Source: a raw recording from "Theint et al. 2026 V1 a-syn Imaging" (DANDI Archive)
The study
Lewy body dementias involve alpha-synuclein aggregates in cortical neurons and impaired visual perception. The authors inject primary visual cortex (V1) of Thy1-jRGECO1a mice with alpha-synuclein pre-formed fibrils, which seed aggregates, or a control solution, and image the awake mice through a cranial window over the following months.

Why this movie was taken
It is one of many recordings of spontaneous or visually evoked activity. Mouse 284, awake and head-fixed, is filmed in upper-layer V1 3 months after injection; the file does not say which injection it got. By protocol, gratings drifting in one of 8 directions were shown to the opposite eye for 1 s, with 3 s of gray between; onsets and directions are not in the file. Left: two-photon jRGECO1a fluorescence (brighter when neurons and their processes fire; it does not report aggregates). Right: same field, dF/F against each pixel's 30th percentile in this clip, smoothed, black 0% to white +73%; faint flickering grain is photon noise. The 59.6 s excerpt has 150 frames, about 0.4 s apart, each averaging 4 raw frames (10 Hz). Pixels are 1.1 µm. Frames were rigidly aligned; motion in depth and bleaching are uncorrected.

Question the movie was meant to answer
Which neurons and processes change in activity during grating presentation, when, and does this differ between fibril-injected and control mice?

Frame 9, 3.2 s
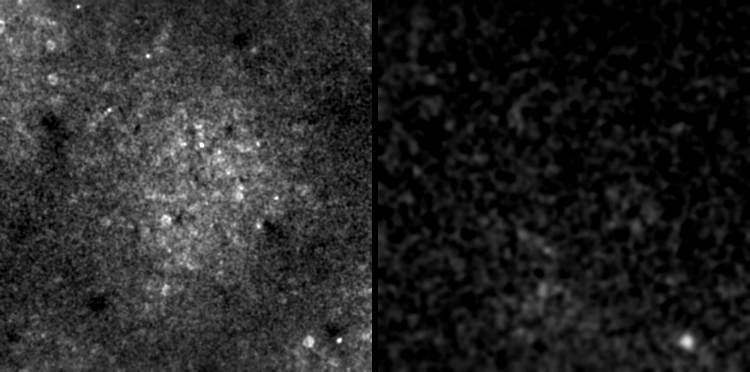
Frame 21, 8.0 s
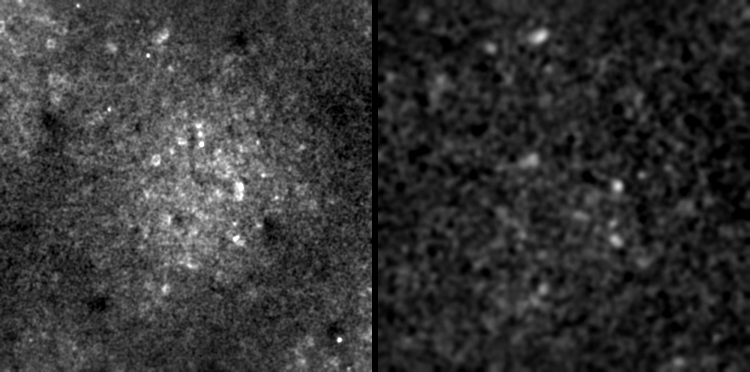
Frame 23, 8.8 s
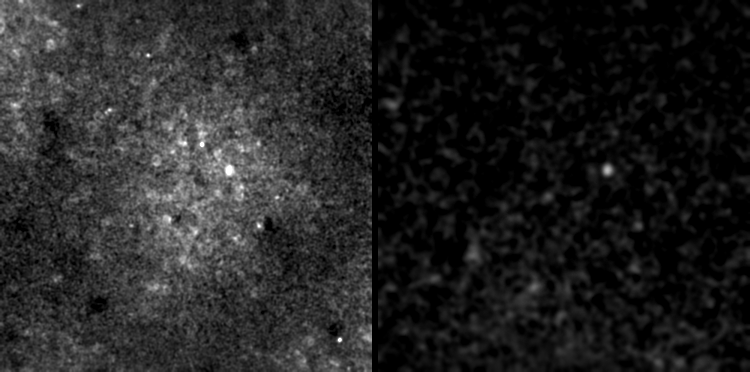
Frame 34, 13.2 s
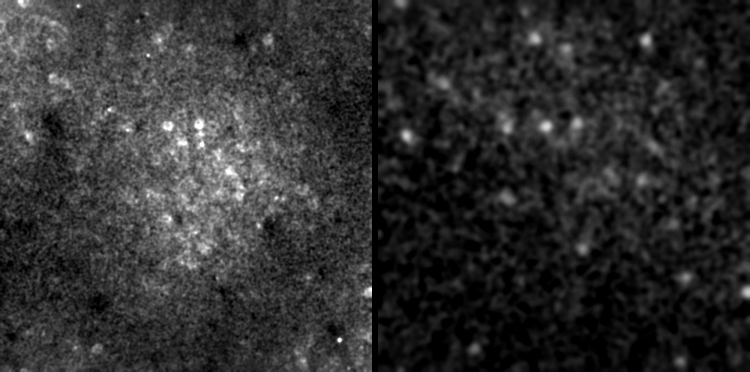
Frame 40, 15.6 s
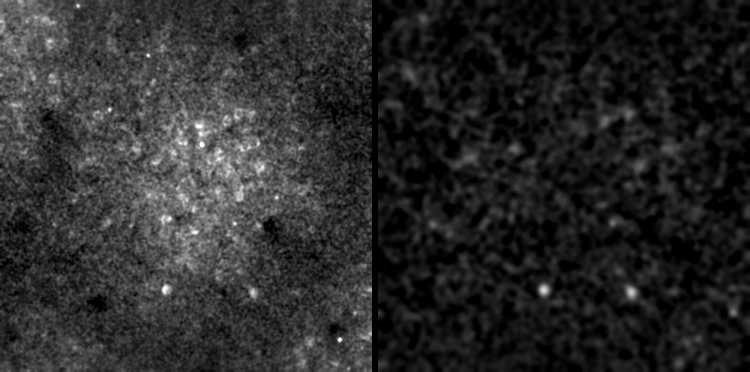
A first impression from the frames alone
Two populations fire at different fixed phases of one 4 s cycle. Frames and notes show the soma below the patch and the lower-right cluster active near 3.2-4.0 s of each cycle (3.6-4.0, 7.6, 11.6, 15.6, 19.6, 23.6 s and on to 59.6 s). Many upper/central cells and the diagonal row fire near 1-2.4 s of the cycle (13.2, 25.6, 38.4, 42.0, 49.6 s). The protocol is 1 s grating and 3 s gray, so one phase may follow grating onset and the other may be an offset, delayed or rebound response. Inference: two onset responses to one stimulus cannot lie about 2 s apart. An off-like or late population could be analysed separately for any fibril effect.

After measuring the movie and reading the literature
Two groups of visual neurons alternate each cycle
While a mouse watches moving stripes every four seconds, 20 of 89 spots measured fire together at one moment and behave as if they prefer particular directions, and another 12 fire more loosely in the rest of the cycle; why the second set does so is untested.

Gratings came every 4 s, and many neurons here keep that beat. Of 89 automatically found ROIs, 28 lock at p<.01, against 0-3 at other periods. All three other grating movies show locking and neither of two spontaneous movies does. Motion, subtraction, frame averaging and excerpting do not explain it: no shift remains, raw discs show it, and spontaneous movies processed alike do not.

The first reader is right that there are two groups. Twenty ROIs, including the soma below the patch and the lower-right cluster, peak together near 3.6 s of the clip's cycle; twelve, commoner in the central patch, are active elsewhere in it. The off-peak preference holds on held-out cycles (p=.002). The reader is wrong that the second group has one fixed phase: it spans 1.1-2.8 s after the first. The named soma is strong in about 7 of 15 cycles, and the anatomical split is only a tendency.

The cells themselves point to the grating phase. In the sharp group the set of ROIs active on a trial recurs eight trials later, as eight directions in fixed order would give: 58 of 67 ROIs, significant in 4 of 4 movies. Off-phase ROIs show 49 of 97 and no significant repeat, though mouse 904 is borderline (p=.054), and the weaker half of the tuned ROIs also fails in two movies. So the sharp group being grating-driven is well supported; the other group lacking tuning is only likely.

What drives the off-phase ROIs is untested, because there is no stimulus log or behaviour record. A brisk response to grating end should come about 1 s after the onset response; most come later. In mouse 904 events begin throughout the rest of the cycle and almost never at the grating response, which fits release from suppression, although selection by phase builds in part of that gap. Against pure release, ROIs keep partly their own latencies in main (p=.0497) and 904 (p=.0003), though not in the other two; in mouse 305 activity is not low at the tuned peak. A mixture of release and delayed responses is likely; I give release 0.4 as the main cause.

The nearest paper opened, PMC4537103, reports a late V1 response after grating flashes, but orientation selective. The source paper could not be opened. Such cells are, by established knowledge, ordinary in V1. Treatment is unknown and five off-phase ROIs exist already at 1 month, so no fibril effect can be claimed. The practical gain is modest: directions appear to cycle in a fixed order of eight, and sharp and off-phase ROIs should be scored separately.

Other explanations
1) Response to grating end (OFF), brisk or varied in latency. For: own latencies; earliest main ROIs 1.1-1.6 s after the tuned group. Against as one brisk event: expected near 1 s, found 1.1-2.8 s (main), 2.5-2.8 s (1 month), 2.3-2.95 s (305). About 0.25 as main cause.
2) Slow rebound or late reactivation, as in PMC4537103. For: delay of about 2 s and own latencies. Against: that response is orientation selective; here no lag-8 repeat detected, with only 7 repeat pairs. About 0.2.
3) Sharp group is the OFF response and the broad one the onset response. Against: direction identity sits in the sharp group in 4 of 4 movies. About 0.05.
4) Neuropil subtraction, motion, averaging or excerpting. Against: present in raw discs, no residual shift linked to phase, absent in 2/2 spontaneous movies processed alike. 4-frame averaging blurs latency to 0.4 s but cannot create a 4 s cycle; 10 frames happen to equal one cycle, yet the same folding finds nothing in spontaneous movies. The excerpt limits direction repeats to 7 pairs. About 0.03.
5) Arousal or movement in the gray period: not testable, could add to 1 or 2. About 0.07.
6) Fibril effect: not testable; off-phase ROIs (5) already present at 1 month in the same mouse.

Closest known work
Nearest: PMC4537103 (Funayama 2015; passages opened). Same: awake mouse V1 fires long after a brief grating. Differs: flashed gratings, late response orientation selective and the majority type there; here drifting gratings, separate ROIs, no tuning detected. Left as new: only the co-existence of both groups in this dataset and the fixed order of eight seen from the cells.
PMC5519560 (searched for offset terms): only a methods passage returned. PMC7092962 (searched): no relevant passage returned.
PMC8643497: abstract start only, not opened; cortical dysfunction after striatal alpha-synuclein seeding.
Recalled, unread: stimulus-suppressed and OFF cells are ordinary classes in mouse V1.

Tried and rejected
Similarity of trial patterns between the groups at offsets -2 to +2 trials: no significant positive match in any movie. Lag 4 (opposite direction): weak, 0.12 in main, 0.05-0.06 in two others. Timing from raw frame 0, by hand: tuned peaks 0.4-0.5 s after multiples of 4 s in three movies, about 3.7 s in main, so onset is not fixed this way. Pure release from suppression as the whole story: weakened by own latencies in 2 of 4 movies. General spatial split: absent in 2 of 4. In the 1-month movie own latency was worse than cell-shuffled (0.06 vs 0.28, 5 ROIs).

